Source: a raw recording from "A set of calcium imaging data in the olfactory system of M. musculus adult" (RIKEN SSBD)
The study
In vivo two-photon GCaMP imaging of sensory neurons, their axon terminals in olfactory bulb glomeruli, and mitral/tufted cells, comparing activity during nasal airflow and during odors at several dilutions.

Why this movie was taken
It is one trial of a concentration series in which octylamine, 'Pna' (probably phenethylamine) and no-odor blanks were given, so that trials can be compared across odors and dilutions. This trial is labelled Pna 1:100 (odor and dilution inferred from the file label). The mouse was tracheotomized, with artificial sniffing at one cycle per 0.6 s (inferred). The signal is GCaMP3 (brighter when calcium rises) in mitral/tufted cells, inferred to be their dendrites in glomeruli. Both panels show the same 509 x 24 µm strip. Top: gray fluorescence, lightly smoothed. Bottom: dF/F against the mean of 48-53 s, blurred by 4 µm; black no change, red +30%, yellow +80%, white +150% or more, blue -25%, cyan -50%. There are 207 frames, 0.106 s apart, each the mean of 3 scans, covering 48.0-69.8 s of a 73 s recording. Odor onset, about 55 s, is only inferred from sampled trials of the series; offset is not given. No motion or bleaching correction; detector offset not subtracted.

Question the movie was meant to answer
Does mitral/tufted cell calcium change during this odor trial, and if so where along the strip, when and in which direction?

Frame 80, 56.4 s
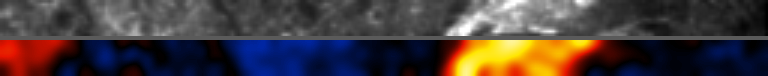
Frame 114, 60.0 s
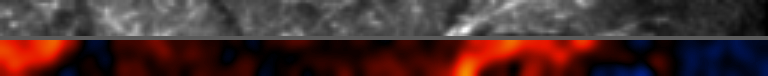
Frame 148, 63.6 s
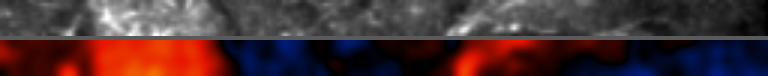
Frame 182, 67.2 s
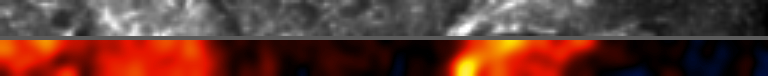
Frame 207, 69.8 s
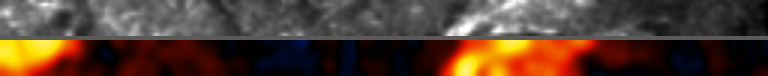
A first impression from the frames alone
Within one tuft, interior processes miss the odor phase and join only after the probable odor end. Seen: from about 56.0 to 61.0 s the band along the gap is strongly raised, but a patch over the interior puncta stays weak and is near or below baseline at 57.9-61.0 s; the puncta are hard to see then. From about 62.3-63.6 s the puncta reappear and the patch fills in, and by 67.9-69.8 s they are bright with an extra raised band beside them. At 56.4 s the excitation also reaches the tuft's far lower part more strongly than it does late. So the second phase is not a simple replay of the first. Established: one glomerulus holds dendrites of many mitral and tufted cells, and cells sharing it can differ in timing and sign. Inference: one subset of sister cells (or tufted versus mitral, or a different compartment) may carry the odor phase while another is suppressed and later rebounds. The notes mention a baseline patch but not its reversal. A small shift in position or focus is the main rival, because the puncta lie near the strip edge.

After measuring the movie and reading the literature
One dendrite spot dims while its surroundings brighten
Inside a patch of mouse smell-relay dendrites that lights up to a strong odor, one of nine bright spots, about 4-7 micrometres wide, dims instead and brightens above its starting level at about the time the odor probably ends; this is one trial, and it is not known whether the spot belongs to the same cell group as the patch around it.

The first reader saw something real but drew it too large, and the cell-type reading cannot be decided here. In the Pna 1:100 trial the tuft beyond the dark gap brightens at 55.6 s. One of its nine compact peaks does the opposite: at 57.5-61 s its core is at 0.75 of baseline while the band along the gap is at 1.68. Its contrast with its own surround is 0.33 of baseline in 6 of 6 sniff bins or near it (0.27-0.40); blank windows stay at 0.87-1.12. At about 62.0-62.7 s it jumps above baseline, close to the 62.0 s at which the band falls in two weaker-odor trials.

The rest of the interior does not miss the odor. It rises nearly twofold and adapts to 1.2-1.3; only 4% of its area lies below baseline. The late brightening involves the whole tuft.

Could processing make this? The pictures are averages of three scans, lightly smoothed, shown with fixed contrast and without motion correction. Averaging and smoothing mix the spot with its bright surround, which would hide a dip, not make one. Measured shifts are too small, and correcting them leaves 0.32-0.33. The excerpt covers 48-69.8 s, so earlier fluctuations are unseen, and a local axial tilt of a thin process in this 24 um strip is not excluded.

Measurements against a clean odor effect: the spot is already at 0.75 at 54.9 s, before the tuft responds; it fluctuates spontaneously; two other peaks of 52, outside this tuft and on the strip edge, fall as far in raw signal.

Octylamine 1:100 also shows dip and rebound, but without an excited surround in that window and with a rise from 60.3 s, before the inferred odor end. At Pna 1:2700 the spot is level and at 1:8100 raised, with no rebound. With one trial per dose this suggests, but does not show, dose dependence.

Is it a sister dendrite? At baseline its surround-subtracted signal follows other glomeruli at least as well as its own tuft in 4 of 5 movies. A crossing process of another cell is therefore at least as likely. What is seen is a focal dip and rebound; cause and identity are untested.

Sister cells of mixed sign and dose dependence are already reported (PMC5890244), as are differing sister tufted cells (PMC6597857) and inhibited or offset cells around glomeruli (PMC3578271). The probable source paper could not be read. At most this is one more, dendritic, example of a known kind.

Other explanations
1. Process of another glomerulus or unrelated cell crossing the area (about 0.35, inside the 'real' 0.65). Favoured by; the far-left peak x69 and the neighbouring glomerulus region (g1: 0.271 early, 0.435 post against 0.312 baseline) also dip and later rise.
2. Local axial tilt or focus (about 0.15). Uniform blur large enough for 0.33 would cut detail elsewhere to 0.50-0.63; measured relative sharpness is 0.90-0.96. A purely local tilt, or a thin process leaving the plane, is not excluded.
3. Spontaneous fluctuation (about 0.15). The dip begins before the band rises, but six consecutive low sniffs have no match in baseline or blank windows.
4. In-plane shift (about 0.03). Shifts of about 1 px leave contrast at 0.90 or more; 3 px in both axes gives 0.49, not 0.33.
5. Clipping, bleaching or processing (about 0.02). The dip is far from clipping and reverses.
6. A separate compartment of a responding cell: untestable here.

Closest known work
Nearest, opened (passages): PMC5890244. Sister mitral/tufted cells of the M72 glomerulus show diverse, concentration-dependent excitation and inhibition; for all odors but the strongest ligand about one third are first inhibited. Same: mixed sign within one glomerulus. Differs: spikes from identified cells. Left as new: only an unlabelled dendritic example with a late rebound, if the process is a sister at all.
PMC6597857 (opened, passages): sister tufted cells differ in timing; mitral/tufted suppression seen with GCaMP6f. Differs: single inhalations, somata.
PMC3578271 (opened, passages): OFF and inhibited responses of juxtaglomerular cells around the parent glomerulus. Differs: mixed cell types, dye, somata.
PMC8059884 (opened, passages): suppression in glomerular glutamate and calcium signals of mitral/tufted tufts, usually shared by input. Differs: whole glomeruli.
PMC11908152 (abstract only): non-monotonic dose responses of mitral/tufted glomeruli.

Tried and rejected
Registration of four segments in five movies (first attempt failed on a library argument; octylamine hit the 6 px search limit, so its punctum was located by its own peak). Sniff phase did not separate A from its surround: A 125, band 124, interior 102 degrees. A whole interior subset was rejected by area and peak counts. Shift and uniform blur were rejected as full explanations. The idea that A and the structure above it (x515, y13) are one process was not supported: their local signals correlate -0.18 to 0.28 at baseline. Baseline correlation did not assign A to its tuft. A further trial could not be opened.

